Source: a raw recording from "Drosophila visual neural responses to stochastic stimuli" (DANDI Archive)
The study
The authors image neurons of the motion-detection circuit in the optic lobe of living fruit flies by two-photon microscopy during visual stimulation. They alter ion channel expression in single cell types to ask how the timing of inputs to the direction-selective T4 and T5 cells sets the speed tuning of motion detection.

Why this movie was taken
It is one of many recordings, from control and manipulated flies, made to measure the response dynamics of individual cell types. This female overexpresses the potassium channel slowpoke in Tm3, an excitatory medulla input to T4 (light-edge cells). Tm3 carries GCaMP6f (brighter when calcium rises; 930 nm excitation). One grey fluorescence panel. The clip runs 0 to 59.69 s (195 frames, each averaging 4 raw frames, about 0.31 s; the stated 13 Hz rate is used, though the series header says 3 Hz), an excerpt of a longer recording. Averaging blurs fast events. Stimulus content and times are not stored; stripes or uniform flicker are probably stray light. Frames appear already motion-corrected, so jumps or black margins may occur; no bleaching correction; fixed contrast; 1 px smoothing; orientation and scale unknown. The clip was not chosen for its content and may be uneventful.

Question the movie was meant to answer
Does Tm3 calcium fluorescence change over the minute, and if so where, when and with what time course?

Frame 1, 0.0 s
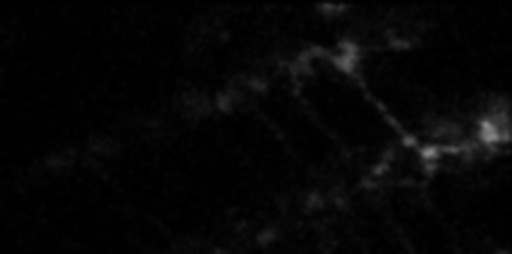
Tm3 neurons are columnar cells of the fly's medulla, repeated across visual space and excited by brightening. In other work, photoreceptor signals reach them largely through L1, whose glutamate release inhibits Tm3 in darkness and falls in light. Tm3 gathers input in outer medulla layers, sends a thin neurite inward to arbors in M9/M10, where it excites T4 dendrites, and continues to the lobula.

Here the cells carry extra Slowpoke, a potassium channel opened by depolarization and calcium. It should hasten repolarization, so calcium transients may be briefer or smaller; one fly without a control cannot test that. GCaMP6f reports calcium, not voltage directly.

At the start, one Tm3 neurite is traced clearly, a thin beaded process joining two knots of arbor. Fainter neurites run roughly parallel to it, and patchy varicosities line up in two bands, probably two medulla layers, though I cannot say which is M10. Some neurites continue beyond one band, as axons bound for the lobula might. Signal is strongest in the varicosities at one end of the traced neurite and a larger cluster beyond, and weak elsewhere. This could mean higher calcium there, or simply more indicator, thicker processes or better focus; only changes over time can separate these.

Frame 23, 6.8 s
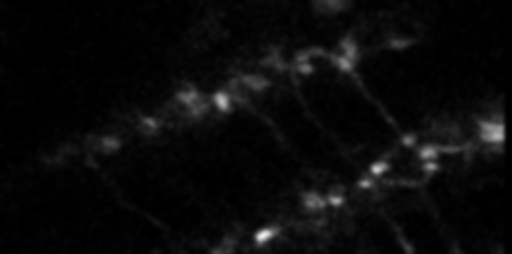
Many Tm3 columns now raise calcium together, after several seconds of decline. From 0 to 4.6 s both bands and the traced neurite faded, consistent with calcium falling toward rest, though slow defocus could contribute. By 5.5 s several varicosities recover, including one in the band containing the other knot of the traced neurite; by 6.8 s both bands light up, including columns far from that neurite that were nearly dark.

The gain differs by column. Swellings midway along the bands and the far terminal of the inner band brighten about five-fold from 4.9 s, whereas the traced column's knot, terminals and neurite all roughly double and only return to about their starting level. That unevenness argues against a simple illumination change and fits columns receiving unequal drive; some refocusing remains possible. A brightening that relieves L1 inhibition is a likely trigger, but the stimulus is unknown. The later rise in the most distant outer arbors could be a moving edge or simply weaker responses there. Those columns' initial dimness therefore probably reflected low calcium, not just little indicator.

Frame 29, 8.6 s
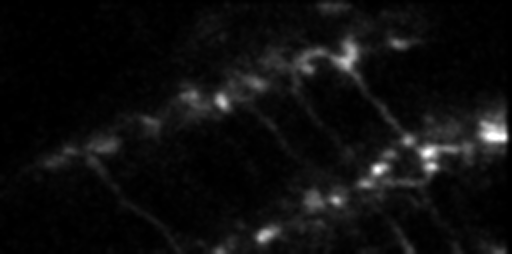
Calcium in the Tm3 terminals next to the traced neurite climbs further, while other columns pass their peak, so the shared rise has become uneven. Midway and distant columns drop by a quarter to a third for one frame at 7.1 s and are above their earlier level by 7.7 s, while the traced column's terminals and the cluster beyond do not dip. The paired varicosities at the inner end of the traced neurite then gain to 8.6 s, about three-quarters above their 6.8 s level, and the cluster gains nearly as much proportionally as the swellings around it. Several swellings in the opposite band, and the strongest one farther along the terminals' band, slip back after 7.7 s. That divergence suggests sustained calcium entry in some columns, perhaps from different positions relative to the stimulus; Slowpoke's contribution cannot be read here.

The one-frame dip spares the traced column, so it is not a general gain change, though it is too brief to interpret further. The most distant column's neurite becomes clear by 7.7 s together with its own arbor, as a shared calcium rise would produce. An axon beyond the terminals sharpens at 7.4 s and then fades, so small focal shifts remain possible.

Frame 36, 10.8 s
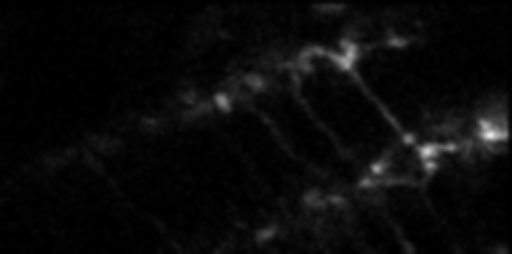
Calcium is now falling across Tm3, and the earlier shared rise is winding down over about two seconds. The swellings fade steadily in both bands from 8.9 s. The most distant columns drop furthest, and their neurite is barely visible by 10.8 s. The paired terminals of the traced neurite and the large cluster beyond start brighter and decline later, the cluster mostly after 10.2 s. My "locally sustained" calcium entry therefore looks more like a delayed decline.

GCaMP6f usually decays within several hundred milliseconds, so this slower fall probably follows waning excitation, with pumps and exchangers clearing calcium as entry through voltage-gated channels drops. Returning L1 inhibition could cause it, but the stimulus is unknown.

The traced neurite barely dims and its two neighbours become clearer while varicosities fade. That fits calcium changes concentrated at synaptic swellings, but the sharpening neighbours also suggest a slight focal tilt, which may exaggerate the loss in distant columns.

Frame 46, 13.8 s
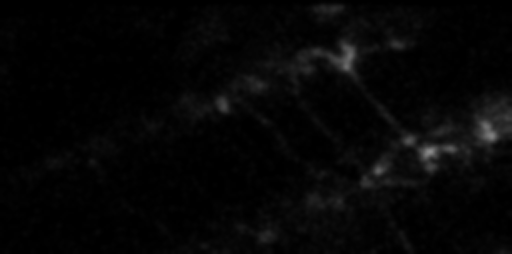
Tm3 calcium continues toward a low level, and the columns that lagged now follow. One of the traced column's paired terminals stays fairly bright until 11.7 s, while the other, which had been losing signal since about 9 s, keeps falling steadily. Both terminals and the cluster beyond are much dimmer by 12.9 s and change little to 13.8 s. Distant columns are already faint, and their neurite is almost lost. This fall and levelling suggests that residual excitation ended and calcium extrusion then outpaced entry. Renewed L1 inhibition is one possible cause, and Slowpoke could aid repolarization, but neither is tested here.

The traced neurite and its neighbours now dim as well, the traced neurite to about half its 10.8 s level, which weakens my earlier contrast between stable neurites and fading swellings: they fade later rather than not at all, so calcium is probably falling throughout the cell, or focus may be drifting. The haze beside the cluster persists while its bright core fades, so defocus could exaggerate the loss there. What remains in the traced column's arbors is probably largely resting indicator fluorescence, though this is not proof of a true baseline.

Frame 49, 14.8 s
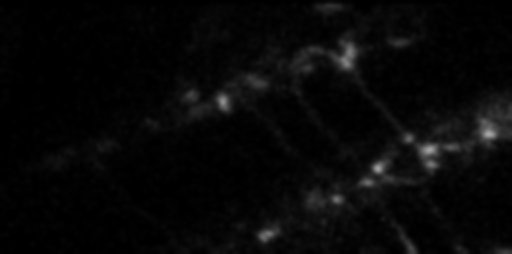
Tm3 calcium rises again, this time abruptly. Both bands stay near their low level through 14.5 s, then many varicosities brighten together by 14.8 s, within about one 0.3 s frame. The strongest gains are in the columns next to the traced one and in the far terminal of the inner band: the neighbours' swellings in the terminals' band nearly double, the far terminal more than doubles, and two swellings in the opposite band brighten too. The traced column's own knot gains less, and the most distant outer arbors only slightly.

Thin neurites between the bands do not brighten, which argues against stray light or a general gain change and fits depolarization opening calcium channels at synaptic swellings. A brightening that relieves L1 inhibition could synchronize columns this way, but the stimulus is unknown. The axons beyond the terminals also become clearer, through calcium or refocusing, so a small focal shift may contribute; one frame cannot exclude it. The low plateau before the rise supports the earlier reading that excitation had largely ended.

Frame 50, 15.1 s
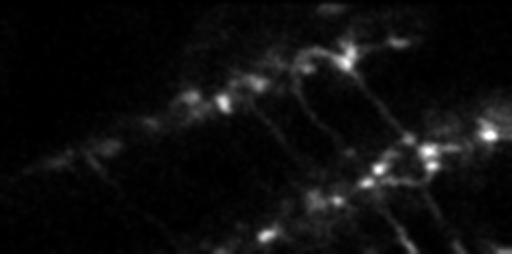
The calcium rise now involves almost every visible Tm3 column and extends beyond the synaptic swellings. The traced column, which had lagged, catches up: its outer arbor and its paired inner terminals brighten strongly within one frame, as does the cluster beyond. Distant outer arbors rise more weakly, with their neurite reappearing near the outer band. This near-synchrony fits a shared depolarizing drive, probably relief of L1 inhibition by brightening, with calcium channels opening in both layers. The lag of a frame or less could reflect a moving edge or weaker input, but is too short here to decide.

The traced neurite now begins to brighten, one frame after the swellings. A gain change would have acted on it at 14.8 s too, so its delay supports calcium entering mainly at the swellings and reaching the thin process later, by spread or by slower entry along it. The axons beyond the terminals, by contrast, brighten with the swellings. The bead at the traced neurite's inner end gains about half its earlier signal, less than the paired terminals beside it, which gain from two-thirds to over double. Those unequal gains favour calcium, although refocusing may contribute.

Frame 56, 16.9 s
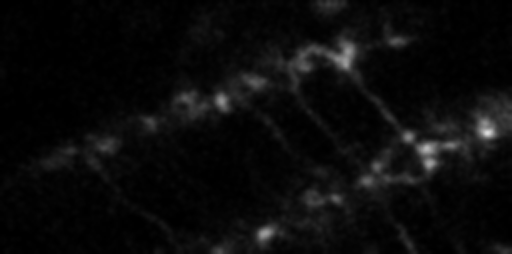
Tm3 calcium sags after a sharp peak but does not simply decay: it settles on a plateau until about 16.9 s. The neighbours' swellings and much of the outer band dim by 15.4–15.7 s, while the traced column's paired terminals and the cluster beyond hold near peak for another frame before dimming. From 16.0 s the paired terminals and cluster change little. The distant outer arbors even gain, reaching their highest level of this event at 16.0–16.3 s, and the far terminal of the inner band recovers after a brief dip.

This peak followed by a plateau suggests that excitation continued at a lower level for well over a second, rather than ending after a brief burst. In other work Tm3 responds transiently to a step of light (PMC6845231), so the plateau may reflect further input, although the stimulus is unknown. The distant columns' later maximum could mean later local drive or weaker early input. Extra Slowpoke could hasten repolarization, but this is untested here.

The traced neurite is brightest at about 16 s, well after its terminals, while axons beyond the terminals fade. The neurite lag resembles the one at onset; a slight focal shift is an alternative.

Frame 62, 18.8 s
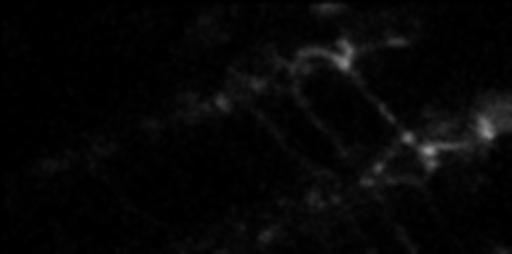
Tm3 calcium now falls from its plateau, and the distant columns are again nearly dark while the traced column retains more signal. In the distant columns, the swellings of both bands lose most of their brightness between 16.9 and 17.8 s, including the strong terminal farther along the inner band, and their neurite is nearly gone by 18.2 s. The traced column's first paired terminal and the cluster beyond fade more gradually, to about three-quarters of their 16.9 s level, while the second terminal loses nearly half.

The same order appeared in the 8.9–13.8 s decline, so it probably reflects stable differences in visual position, input strength or resting indicator signal, although a repeated focal tilt could mimic it.

Because this fall started only after the plateau, its slower course in the near columns suggests slowly waning drive or slow calcium extrusion rather than a long tail of one short excitation. The inner bead dims by about a fifth and the traced neurite by about a quarter, so they follow the terminals rather than holding constant; the remaining signal is probably partly resting indicator fluorescence.

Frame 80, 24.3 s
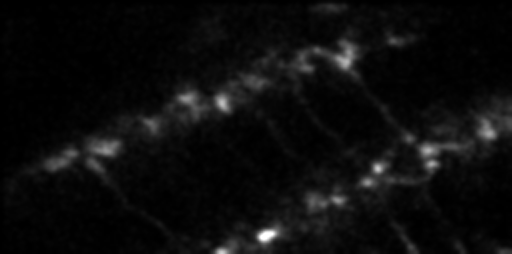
Tm3 calcium bottoms out and then rises a third time, now most strongly in the distant columns. Both bands fade to their dimmest around 20.6–21.2 s. A small recovery at 21.5 s partly lapses by 22.2 s. From 22.8 to 23.1 s, swellings near the traced column, midway along both bands and at the far terminal of the inner band brighten. After a brief lull they climb again at 24.0 s, and by 24.3 s the far outer arbors go from nearly dark to bright while the far terminal becomes the brightest structure. The traced column's terminals and the cluster beyond gain only modestly.

This staged rise fits depolarization that strengthens in two steps, with the far outer arbors joining only in the second. The far terminal is among the first to respond, so a brightening edge sweeping simply from near to far columns is not required; uneven local relief of L1 inhibition would also fit, but the stimulus is unknown. The strong distant response corrects my suggestion that stable differences in input strength or indicator explain those columns' weakness.

The traced neurite and its inner bead do not brighten beside rising terminals, arguing against a general gain change. The distant neurite's return could be calcium or focus.

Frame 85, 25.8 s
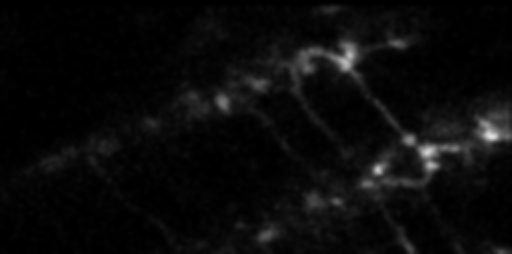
Calcium in the distant Tm3 columns collapses after its peak, while the traced column and the cluster beyond it hold or gain signal. The far outer arbors and the strongest inner-band terminal stay high until about 24.6 s, fall steeply through 25.2 s and are faint by 25.8 s. The distant neurite remains traceable at 25.5 s, after its arbor has largely faded, so defocus alone is unlikely: excitation probably ended there and extrusion overtook calcium entry. Returning L1 inhibition could cause this, with extra Slowpoke hastening repolarization, but neither is tested.

The paired terminals gain about a quarter and the cluster about half, perhaps because their drive comes later or lasts longer, as a moving edge might produce. The traced neurite doubles, and the bead and neighbouring neurites also become clearer. In the 15 s event this neurite likewise brightened after its terminals, so its rise here may be delayed calcium in the thin process. A focal tilt toward these columns could look similar and would exaggerate the contrast between the two regions, so I would not read the whole gain as calcium.

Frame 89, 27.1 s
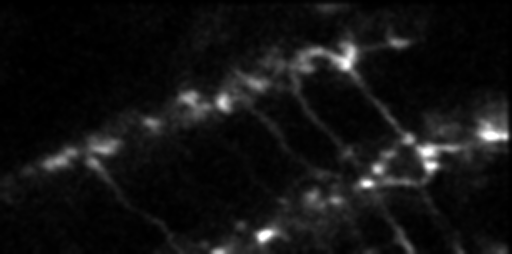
Calcium surges again across Tm3, in the near columns first and then, most strikingly, in the distant ones, less than three seconds after the distant columns' last peak. These cells can therefore be driven again soon after a strong response. At 26.2–26.5 s the traced column's outer knot and paired terminals already brighten while the distant outer arbors are still fading to near darkness. A far terminal in the inner band strengthens at 26.8 s with only slight outer-band gains, then the distant arbors jump together by 27.1 s, as does a swelling beside the traced terminals. This fits renewed depolarization opening calcium channels in both layers, perhaps after brightening relieves L1 inhibition; the small inner-band lead could reflect different columns or faster local calcium entry.

From 25.8 to 27.1 s the paired terminals gain between a third and a half and the inner bead about a quarter, while the distant arbors rise about four-fold. A simple focal tilt should trade one region for the other, yet both are bright at 27.1 s, so calcium is the better reading, with some refocusing possible. The distant columns' changing rank across events weakens my repeated moving-edge explanation, at least for one edge with a fixed direction; varied local input would also fit.

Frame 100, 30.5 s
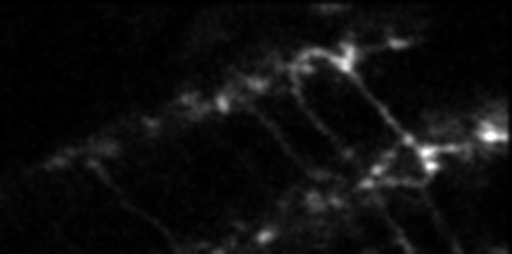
Calcium drains from the distant Tm3 columns again, but more slowly and less completely than after their previous peak. Their outer arbors lose much of their brightness by 28.3 s, then fade gradually to about a third of their peak at 29.8–30.5 s, still well above their dark level near 20 s; a slight lift at 29.2 s, shared with the far terminal, is too small to call a response. The strong far terminal in the inner band declines over the same period. These arbors largely emptied within about a second near 25 s, so calcium extrusion can be fast here. The slower fall therefore probably reflects waning or intermittent excitation, which makes the slow extrusion I suggested at 18.8 s less likely.

The traced column's paired terminals and the cluster beyond change by only about a tenth, while its inner bead rises until 28.3 s and then loses over a quarter, and a neighbouring terminal swelling dims late. This points to column-specific calcium changes rather than bleaching or a general gain change. The distant neurite dims but stays traceable, so defocus may contribute without explaining the whole loss.

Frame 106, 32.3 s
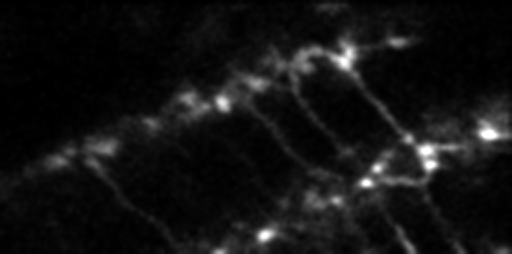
Calcium rises again across Tm3, about five seconds after the last surge, with the largest proportional gain in the distant columns. Their outer arbors stay dim through 31.7 s, with only frame-to-frame wavering, then double by 32.3 s, as do swellings midway along that band to a lesser degree. The strong far terminal in the inner band brightens in the same 32.0 s frame, so the small inner-band lead seen near 27 s does not repeat, which weakens faster local calcium entry as its explanation.

Renewed depolarization, perhaps as brightening relieves L1 inhibition, probably opens calcium channels in both layers. The rises so far are irregularly spaced, which fits fluctuating input better than a regular stimulus, although spontaneous activity is not excluded.

The traced column takes part: its outer knot and paired terminals gain about a quarter to a third, the cluster beyond somewhat less, and a neighbouring terminal swelling about two-thirds. The traced neurite changes little. Near and distant columns therefore brighten in the same frames by different amounts, which argues against both a uniform gain change and a focal tilt that would favour one side.

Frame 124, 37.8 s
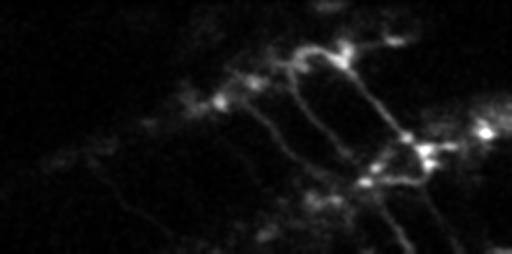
Tm3 calcium stays high for about four seconds and then drops across many columns within about one. After a small early peak at 32.6 s, the distant outer arbors hold at about two-thirds of it from 33.5 to 35 s, weaken, then fall steeply between 36.6 and 37.5 s and are almost dark by 37.8 s. The far terminal in the inner band holds until about 35.4 s, steps down, and loses over half its remaining signal in the same second. Swellings midway along the outer band and beside the traced terminals also dim then, by about a fifth to a quarter. This hold and shared fall suggests that a sustained excitatory drive ended near 36.6 s, after which extrusion overtook calcium entry. Returning L1 inhibition could cause it, but the stimulus is unknown.

The traced column's paired terminals and inner bead climb until about 35–36.5 s and then lose only a little, partly because their brightest points reach the recording's display limit, which hides changes. Bleaching is an unlikely cause of so abrupt a fall. The distant neurite fades along with its arbors while the nearer neurites stay clear, so a focal tilt could add to the distant loss, but not to the dimming of near swellings.

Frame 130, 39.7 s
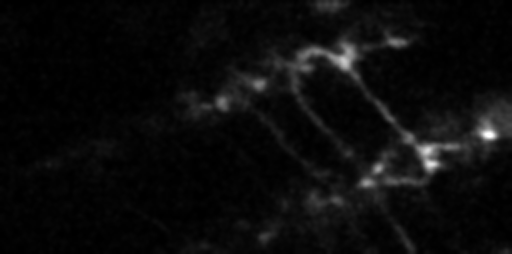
Tm3 calcium keeps sinking toward a low level, and no new response begins in either band. The distant columns, already nearly dark, now fade almost completely. The loss also reaches the columns that had held steady: the traced column's paired terminals lose between a seventh and a quarter of their signal, and the neighbouring terminal swellings and those midway along both bands lose a quarter to two-fifths, with small frame-to-frame wavering. This gradual decline fits the last residual excitation ending, with calcium extrusion exceeding entry. Returning L1 inhibition could cause it, but the stimulus is unknown.

The traced neurite's inner bead loses about a third of its signal and the axons beyond the terminals weaken too, while the cluster's bright core persists. The bead has risen and fallen with its column in earlier events, so its dimming here fits calcium falling throughout the cell and does not by itself indicate focal drift. The traced neurite fades least, by about a seventh. The fade over two seconds is too quick for bleaching alone. With the distant columns so dim, any renewed drive there should be easy to detect.

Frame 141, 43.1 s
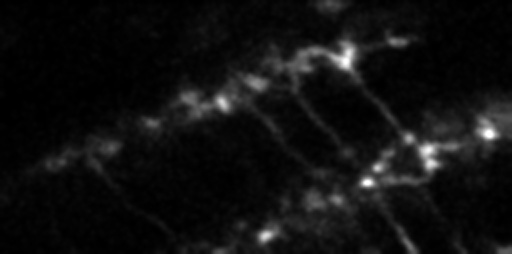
Calcium rises again in Tm3 columns along both bands, in two steps spread over more than a second, unlike the sharper jump at 14.8–15.1 s. The cells drift down to their lowest level at about 41.5 s. The distant outer arbors and the far inner-band terminal brighten clearly at 42.2 s, pause through 42.8 s and gain most at 43.1 s. The swelling beside the traced column's terminals brightens mainly in the last step. Excitation that strengthens in stages, perhaps as L1 inhibition lifts, would explain this shared calcium entry, though the stimulus is unknown. The rise comes about ten seconds after the one at 32.0 s.

The traced column's outer knot and paired terminals gain more than a third. Its inner bead recovers to nearly half again its low level, while the neurite between them does not brighten, so the bead's earlier dimming was probably falling calcium. The distant neurite reappears at 42.2 s together with its arbor, not before it, which fits a calcium rise there; one of the axons beyond the terminals clears slightly at 41.8 s, so a little refocusing cannot be excluded.

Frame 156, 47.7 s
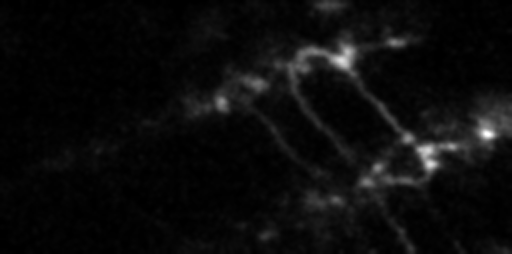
Calcium in the nearer Tm3 columns stays high for over three seconds, then falls within about one. The swellings beside the traced column's terminals and midway along the outer band remain near their 43.1 s level through 46.8 s, with only small wavering, but are much dimmer by 47.7 s. The rise and fall come about ten seconds after those at 32.0 and 36.6–37.5 s, which suggests a drive timed in epochs of about five seconds. In other work Tm3 responds transiently to five-second flashes (PMC6845231), so this plateau probably reflects repeated or fluctuating input within the epoch, blurred by GCaMP6f and averaging. Control flies of this study also hold Tm3 calcium high for about five seconds every ten, so the long elevation is not peculiar to extra Slowpoke, whose effect on duration cannot be judged here.

The distant outer arbors instead fade gradually from 43.7 s and are almost dark by 47.7 s, while the far inner-band terminal weakens from about 44 s before its final drop. The traced and neighbouring neurites stay clear as nearby swellings collapse, which favours calcium loss over defocus there; the distant neurite disappears, so focal drift may contribute farther away.

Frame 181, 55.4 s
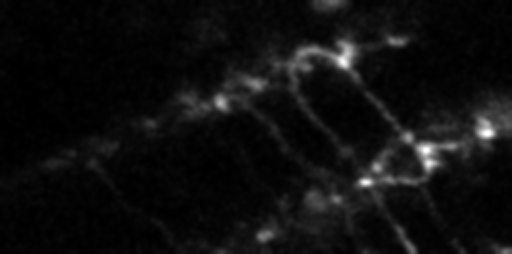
Tm3 calcium sinks to another low, then jumps across nearly all visible columns, and the distant columns begin to lose the response first. Until 51.7 s the paired terminals, the cluster beyond, the outer knot and the traced neurite all dim, consistent with extrusion exceeding entry, though focus may contribute. Between 52.0 and 52.3 s both bands brighten within about one frame, the midway swellings, distant outer arbors and far inner-band terminal all about doubling. This shared rise comes again about ten seconds after the previous one, which strengthens the case for a regularly timed drive. It fits renewed depolarization, probably as L1 inhibition lifts, but the stimulus remains unknown.

At 52.9 s the terminals have recovered while the traced neurite is still faint, which favours calcium entry concentrated at synaptic swellings over a general gain change. The distant arbors weaken through 54.2 and 55.4 s, whereas the traced column's terminals hold or gain, so its drive probably lasts longer. The traced neurite grows clearer from 53.2 s on, again behind its terminals, as delayed calcium in the thin process would; the axons beyond the terminals brightened earlier, with the swellings. A focal tilt could still exaggerate the divergence.

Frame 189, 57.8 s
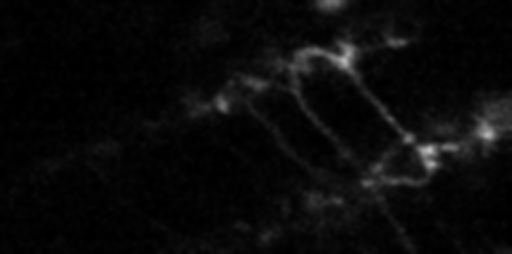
Calcium now falls together across Tm3 after holding for about a second and a half, which suggests that a shared excitatory drive has ended. Through 56.9 s the paired terminals, the cluster beyond and the far inner-band terminal stay high, and the distant outer arbors even recover slightly. Between 56.9 and 57.5 s nearly every column dims, and by 57.8 s the distant arbors and far terminal are almost dark, while the paired terminals keep about two-thirds of their signal. The fall comes about five seconds after the rise at 52.3 s and ten after the last fall, the third such repeat. Calcium extrusion probably overtook entry as the cells repolarized, perhaps because L1 inhibition returned. Extra Slowpoke could assist but is not tested.

The distant recovery and common fall weaken my last note's view that the traced column's drive lasts longer.

The traced neurite remains clear beside fading terminals, arguing against a general gain change or bleaching, whereas its inner bead loses about a quarter along with the terminals. The distant neurite and the axons beyond the terminals fade too, so a focal tilt may exaggerate the loss there.

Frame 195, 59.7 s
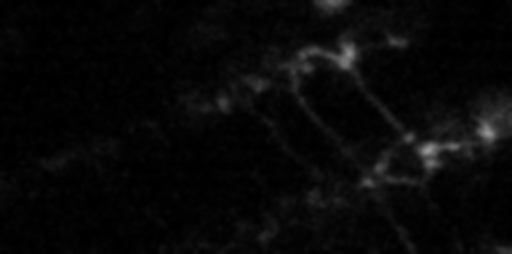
Tm3 calcium settles toward another low as the clip ends, with the steep fall giving way to a slow tail and no new response. The midway swellings of both bands lose about a third of their remaining signal by about 59 s, while the traced column's outer knot and paired terminals dim gently and the cluster's core persists. Residual calcium is probably being cleared after the drive ended. The distant arbors stay almost dark, with only flicker-sized wavering, but the traced column ends two to three times brighter than at its first low near 4.6 s, through residual calcium or a slow change of focus.

The traced neurite and its neighbours also fade gradually, so their clarity at 57.8 s was probably a lag behind the terminals; slow defocus could look the same.

Over the minute, Tm3 calcium rose repeatedly, sometimes across nearly all columns and sometimes mainly in distant ones. The rises were uneven in spacing at first, but from 32 s they became regular, with about five seconds high and five low. Rises took one frame to over a second, and falls one to several seconds. A visual stimulus in timed epochs would explain this, but neither its content nor Slowpoke's effect can be established here.

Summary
Tm3 cells are columnar medulla neurons that brightening excites, in other work through relief of L1's glutamatergic inhibition together with GABAergic inhibition (PMC6845231); their inner-medulla terminals excite T4. Depolarization opens calcium channels, and extrusion clears the calcium when drive ends. GCaMP6f reports this calcium, not voltage, in two bands of varicosities joined by thin neurites.

Calcium fell at first, then rose in both bands by 6.8 s and drained by about 13.8 s. A sharp rise at 14.8–15.1 s involved nearly all columns and settled on a plateau until 16.9 s. Rises at 22.8–24.3 and 26.2–27.1 s were strongest in distant columns, which emptied within about a second near 25 s. From 32 s the activity became regular: calcium rose at 32.0, 41.8–43.1 and 52.3 s and fell across columns at about 36.6, 46.8 and 56.9 s, with a low at the end. A visual stimulus in epochs of about five seconds is the likely drive of this second half. Small focal shifts may exaggerate some differences.

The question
The movie answers this partly. Tm3 fluorescence clearly changes, mainly in the varicosities of both bands. Between 14.5 and 15.1 s, swellings brighten within one or two frames; at 14.8 s they do so without the thin neurites between the bands, which favours calcium over a general gain change. Distant arbors peak at 24.3 s and are faint by 25.8 s, while the traced column's terminals stay bright. At 39.7 and 59.7 s distant columns are nearly dark.

Rises take one frame to over a second, and falls one to several seconds. These times assume 13 Hz; at the header's 3 Hz they would be about four times longer. The ten-second cycle also appears in two control flies of the study and matches the five-second flashes used in other work, which makes 13 Hz the more natural reading. The brightest terminals reach the display limit around 27–38 s, so their changes there are understated. Focus changes, unknown stimulus timing and no matched control prevent measuring Tm3 response dynamics or Slowpoke's effect.

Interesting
1. Columns change rank between events: distant outer arbors respond weakly at 14.8 s but strongly at 24.3 s. Local visual input could differ by column, rather than fixed differences in sensitivity. Moderately sure, since focal tilt could contribute. Map receptive fields with local flashes during volumetric imaging.

2. From 32 s Tm3 calcium is high for about five seconds in every ten, although Tm3 is reported to respond transiently to five-second flashes (PMC6845231). Control flies show the same cycle, so fluctuating input within each epoch, rather than extra Slowpoke, may hold calcium up. Sure of the cycle, unsure of its cause. Compare steady and flickering five-second epochs in control and Slowpoke flies, with voltage imaging.

3. The traced neurite follows its terminals with a delay of about 0.6 s, rising later and fading later, whereas the distant neurite and the axons keep pace with the swellings. Calcium entry may concentrate at synaptic sites and spread or clear more slowly in some neurites. Moderately sure of the delay, weakly of the cause, because slow refocusing also affects the near columns. Co-express a calcium-insensitive red marker for ratio imaging, and tag calcium channels to locate them.

